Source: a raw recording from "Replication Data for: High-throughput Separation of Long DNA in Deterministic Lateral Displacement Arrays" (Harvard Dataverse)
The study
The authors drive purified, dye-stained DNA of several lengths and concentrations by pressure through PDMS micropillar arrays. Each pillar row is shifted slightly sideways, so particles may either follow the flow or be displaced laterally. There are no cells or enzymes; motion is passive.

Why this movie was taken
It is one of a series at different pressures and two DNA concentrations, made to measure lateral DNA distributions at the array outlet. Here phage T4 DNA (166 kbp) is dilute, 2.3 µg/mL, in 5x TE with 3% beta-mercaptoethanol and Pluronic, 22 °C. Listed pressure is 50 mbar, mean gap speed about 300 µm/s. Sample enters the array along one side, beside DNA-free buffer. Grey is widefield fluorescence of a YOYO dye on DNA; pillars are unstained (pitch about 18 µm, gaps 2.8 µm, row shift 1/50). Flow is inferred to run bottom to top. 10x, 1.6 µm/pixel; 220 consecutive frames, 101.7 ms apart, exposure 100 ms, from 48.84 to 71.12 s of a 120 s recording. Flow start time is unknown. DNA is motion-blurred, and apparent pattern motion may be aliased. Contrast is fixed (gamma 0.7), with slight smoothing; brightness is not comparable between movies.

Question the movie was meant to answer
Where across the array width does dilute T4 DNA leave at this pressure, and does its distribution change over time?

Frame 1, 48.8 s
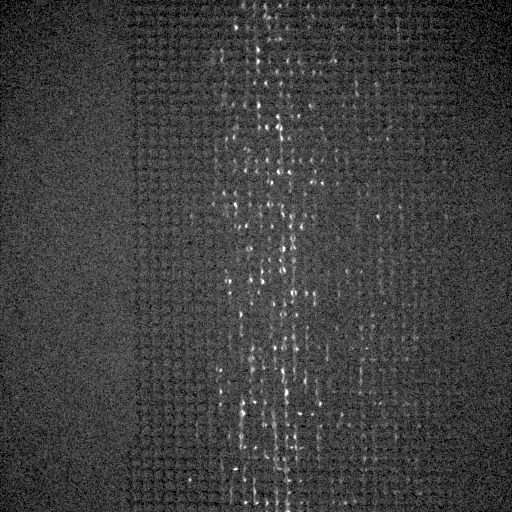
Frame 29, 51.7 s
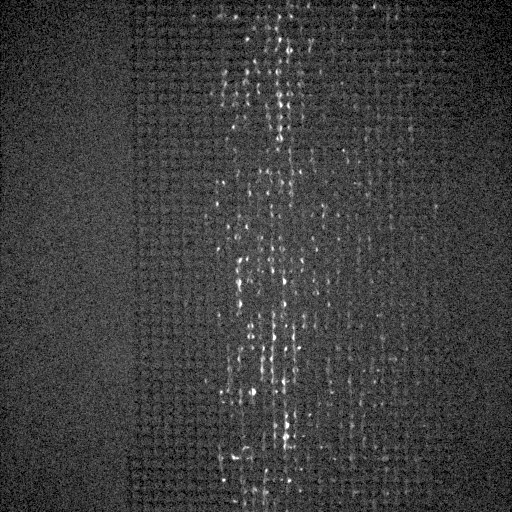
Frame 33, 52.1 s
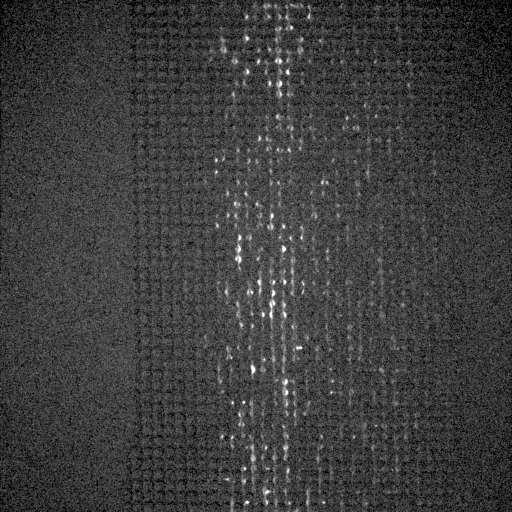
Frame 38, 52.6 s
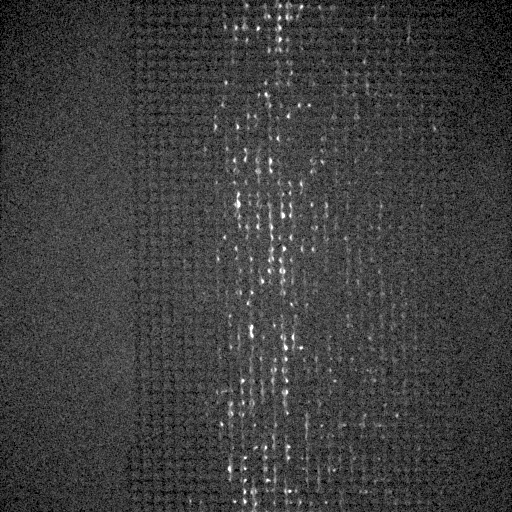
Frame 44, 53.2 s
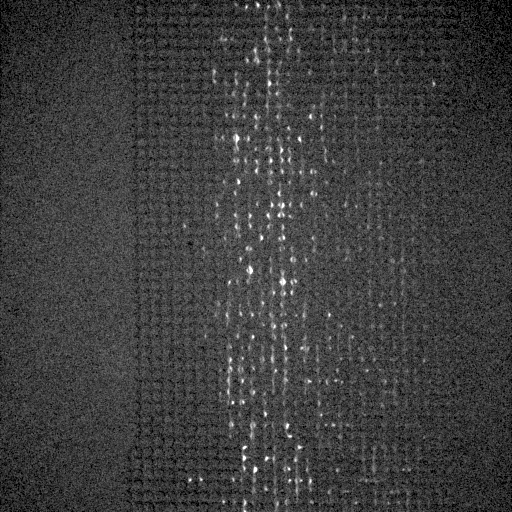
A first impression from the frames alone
Zigzag lane changes are concentrated in one zone of each array period, near the side-wall step. Seen: sideways-lying DNA pieces recur almost only in about the upstream 16 rows, centred near the step in the array edge, and are rare through the middle of the view. The notes count 274 of 288 crossings directed away from the near edge. Established: an ideal 1/50 array should leak about 1/50 of the flow sideways at every row, so crossings should be spread along the period. Inference: walls that run parallel to the tilted columns and then step once per period would suppress cross-flow between steps and release it near them. In a porous-medium picture such a disturbance decays over about width/pi, roughly 165 um or 9 rows for a 520 um array, close to the observed half-extent. If all the sideways flux passed in about 16 rows, the effective local shift would be nearer 1/16. The usual empirical rigid-sphere formula then gives a critical size near 1.0 um instead of 0.6 um. Sorting would then happen in short bursts under different local conditions, so the nominal critical size may not describe this device.

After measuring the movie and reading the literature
DNA goes sideways mostly near side-wall steps
In this DNA-sorting pillar array, DNA is seen lying sideways between pillar rows mostly in a band around the place where the channel's side walls step by one pillar, and rarely midway between steps, which fits a known side-wall effect on the flow, although the flow itself was not imaged.

What is not tested comes first: no flow tracer, no true wall layout, no second device. The position of the events is seen; its cause is inferred.

Long DNA in this sorter should either stay in a tilted lane between pillars or slip sideways, and in an ideal array slipping should be equally likely at every row. In the main movie I found 615 bright sideways pieces; 81% lie in the last 16 of 46 rows, with none at pillar-centre controls. Only 9 were found at 415 middle sites, where as much DNA flows and where 92.5% of injected events are recovered. The contrast depends on the threshold: 147-fold at 6 sigma but 4-fold at 3 sigma, partly because neighbouring lanes glow into the gap. The concentration holds at every threshold; a single fold value does not.

Averaging or excerpting is unlikely to have made it. Events were detected in single frames, all thirds of the 22 s excerpt agree, and the band appears at both ends of the field. The frame edge, however, shortens the apparent band. Folded on the period, 90% of events span about 19 rows at 50 mbar, 23 at 100 and 30 at 500, with medians within two rows of the wall step in 3 of 3 movies, all apparently of one device. At 500 mbar the middle is not empty.

A sideways piece is not shown to be a lane change. On average DNA arrives from the left lane and is afterwards in both lanes, as if draped round a pillar. Event by event most cases are unclear (229 of 361 on entry, 218 of 362 on exit). The first reader's 274 of 288 directed crossings was not reproduced.

The likeliest cause is the side wall. Both walls follow the tilted columns and step back at the same row, while column tilt is uniform. An idealised porous-medium model gives mid-array leakage of 1.76 times nominal at the step and 0.46 between steps. Against it, the band's edge slopes across lanes, the 50 mbar band is narrower than the modelled one, and my lane-centroid flux test failed. The proposed 1/16 shift and 1.0 um critical size are not supported. Crossing phase inherited from the inlet remains a rival.

The principle is known. The nearest paper opened, review PMC7770818, describes side walls making the critical size vary periodically along the channel. What remains new is a row-by-row example with long DNA, deep inside one 1/50 array. In the passages read, the source paper mentions DNA stretched across the flow but not where this happens. Beads, or a simulation of the real walls over several periods, would settle it.

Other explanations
(a) Detection or imaging artefact: about 1%. Against: injection recovery 92.5%, zero pillar-control events at 6 sigma, similar node occupancy, band at both ends of the field. Lane glow does inflate low-threshold counts.
(b) Local pillar defect or changed row shift: about 5%. Against: uniform column tilt and the band at the top. Sub-pixel gap changes, or a repeating mask error with the same period, are not excluded.
(c) Crossing phase inherited from the inlet, so that molecules zigzag at the same rows each period: about 12%. For: also periodic, and could give the sloping edge. Against: no reason to centre on the wall step. Untested: needs an inlet-to-outlet series.
(d) Extra transverse flow from anisotropic array permeability: about 5% as main cause; might add the slope. Untested.
(e) Polymer hooking alone: about 2% as explanation of location, since it should be uniform over rows; it may describe what the pieces do once drawn sideways.

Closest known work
Nearest, opened: PMC7770818 (review). Its Sidewall Effect section reports, from its ref. 32 (Wiley 2017; a matching title, Pariset, Small 2017, is listed in PMC6288093), a critical diameter that varies periodically along the channel, highest at wall rows without side pillars, with zigzag there and displacement elsewhere, weaker with more columns; it also gives Inglis's wall-gap correction. Same: proposed cause, period, zigzag at one wall phase. Left as new: long flexible DNA instead of particles, N=50 with about 30 columns (there N=22 with 10 or 100), a per-row map, and the band reaching lanes well inside the array. The 2017 original was not found and not read. PMC11506467 (opened): uncorrected boundaries disturb streamlines and lower cell-separation efficiency by about 5%; no map along the period. PMC6288093 (opened): nothing on this in the passages read. PMC9611613 (opened): source; sideways DNA without location.

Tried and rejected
First lattice fit sat 1-2 px off the lanes; refitted on dark pillar centres. Lane-centroid flux test was noisy and uninterpretable, so no flux is claimed. A direction score without per-site baselines averaged to zero at 50 and 100 mbar (-1.38+-1.28, 0.03+-0.47) and only 0.98+-0.21 at 500; event-triggered averages show entry from the left lane, but the per-event test is weak: entry left v right 554 v 168 of 1,680 at 100 mbar (null 303 v 307), 562 v 339 of 3,454 at 500 mbar (null 444 v 430); exit old v new lane 434 v 277 (null 304 v 294) and 432 v 461 (null 414 v 448). A switch from old-lane to new-lane exit with speed, suggested by the averages, is therefore dropped. The single '100-fold' contrast is dropped because it falls to about 4-fold at 3 sigma. A wall-step offset as cause of the slope is rejected.

